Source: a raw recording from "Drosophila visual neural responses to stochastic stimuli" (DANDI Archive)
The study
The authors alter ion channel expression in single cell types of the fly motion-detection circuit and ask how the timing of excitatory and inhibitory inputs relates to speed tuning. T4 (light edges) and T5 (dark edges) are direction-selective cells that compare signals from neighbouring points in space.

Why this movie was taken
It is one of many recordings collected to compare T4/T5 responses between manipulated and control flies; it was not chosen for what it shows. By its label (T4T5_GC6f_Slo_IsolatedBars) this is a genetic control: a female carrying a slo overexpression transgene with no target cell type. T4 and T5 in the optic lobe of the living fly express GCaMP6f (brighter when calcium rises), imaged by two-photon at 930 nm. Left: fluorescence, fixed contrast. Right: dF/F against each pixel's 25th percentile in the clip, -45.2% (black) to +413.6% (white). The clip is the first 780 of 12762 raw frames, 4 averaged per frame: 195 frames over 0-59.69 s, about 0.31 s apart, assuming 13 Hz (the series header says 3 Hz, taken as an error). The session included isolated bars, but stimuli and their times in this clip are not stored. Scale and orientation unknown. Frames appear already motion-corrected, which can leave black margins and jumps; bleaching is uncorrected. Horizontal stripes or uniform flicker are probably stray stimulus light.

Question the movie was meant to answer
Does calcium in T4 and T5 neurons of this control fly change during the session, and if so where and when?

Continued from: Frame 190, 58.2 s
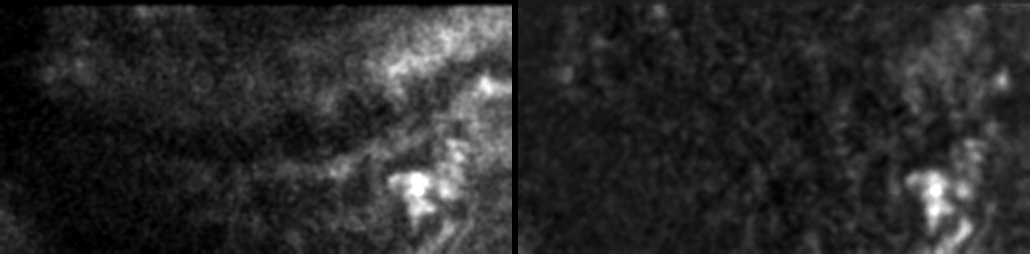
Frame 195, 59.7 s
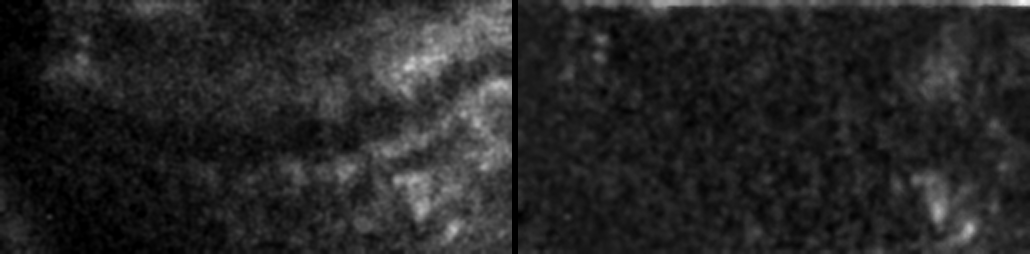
T4/T5 terminals below the lower band's dense tip finally stop responding, and most of their calcium clears before the clip ends. The central cluster strengthens slightly at 58.5 s, mainly in its part farthest from the edge, and is still bright at 58.8 s. It then loses much of its fluorescence and dF/F by 59.1 s, leaving a weak remnant at 59.7 s. A long plateau followed by a quick fall suggests sustained or repeated input that ended abruptly, with indicator decay supplying the tail. The chain nearer the dense end fades by 58.8 s, so no sweep follows, while the elongated process below again outlasts its neighbours.

The dense tip fades over the same period, largely by 58.5 s. Its overall brightness rose and fell smoothly through the small tissue shifts, so calcium entry there remains the better reading. The faint, diffuse upper-band patch declines steadily from the response before it, so it is probably the tail of calcium clearance rather than a new event or displacement.

Over the clip, calcium therefore rises in local groups of terminals at 8–13, 23–35, 42–47 and 52–59 s, separated by near rest. Four of these responses are ordered sweeps, two in each direction, as expected of moving input. The cause of the others remains open without stimulus times.

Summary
T4 and T5 compare excitatory and inhibitory inputs from neighbouring points in space. From other work, preferred motion depolarizes them, calcium enters, and their axons signal direction in four lobula plate layers [PMC5582866]. The labelled bands here are probably layers of those terminals, and the lower band probably holds two.

Calcium stayed near rest until 8.0 s, when fluorescence rose broadly and several small sites lit up. A sweep of activation crossed the outer part of the lower band toward its dense end at 11.4–12.6 s and again at 23.7–24.9 s. The strongest period began at 27.7 s along the upper band's edge, shifted into the lower band by 29.5 s, and involved the dense ends of both bands at 32.3–33 s. A wave then passed along the lower band's edge, away from the dense end, at 33.8–35.1 s. Near rest followed, broken by a small upper-band spot at 41–45 s and a second edge wave in the same order at 46.2–47.4 s. Activity returned at 51.7–54 s and 56–59 s, and most calcium had cleared by 59.7 s. Single boutons often rose and fell within about a second.

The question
Yes: calcium changes in T4/T5 processes of this control fly, in local groups within both bands, at 8–13, 23–35, 42–47 and 52–59 s. The movie answers where and when clearly for the stronger events, because separate boutons brighten in fluorescence and dF/F while their neighbours stay dim (12.6, 24.3, 28.9, 32.3, 34.2–34.8, 46.5 and 56.9 s, against rest at 36.9–40.9 s). Weak lines along band edges remain uncertain because the tissue moves. The cause is only partly answered. The four sweeps are probably evoked: sweeps at nearly the same times, with the same reversal between the second and third, appear in several other flies recorded in this study, both controls and manipulated. The remaining events do not line up with those flies, so evoked and spontaneous activity cannot be separated there, nor T4 from T5. One clip of one control says nothing about the effect of Slo.

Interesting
First, opposite sweeps used different parts of the lower band: toward the dense end in the outer part (12 and 24 s), away from it along the edge (34 and 46 s). Two adjacent layers with opposite preferred directions, each answering a stimulus moving its way, would explain this. I am confident of the order and the separation, less of the layer identity. Stimulus logs, or gratings in both directions with layer-specific drivers, would test it.

Second, the upper band responded before the lower at 28–29.5 and 52–53.8 s, but both were active at 32.3 and 56.6–58 s. The upper edge lit up with no clear order along it at 28 s, which might fit a layer tuned to motion across the imaging plane. Confidence is low; moving gratings in four directions, with T4- and T5-specific drivers, would test it.

Third, some lower-band boutons and an elongated process outlasted their neighbours near 33 and 58 s. Calcium entry or clearance may differ between terminals, or input may have lasted longer. The persistence is moderately secure, its cause unknown; repeated brief flashes with simultaneous voltage and calcium imaging could separate these.

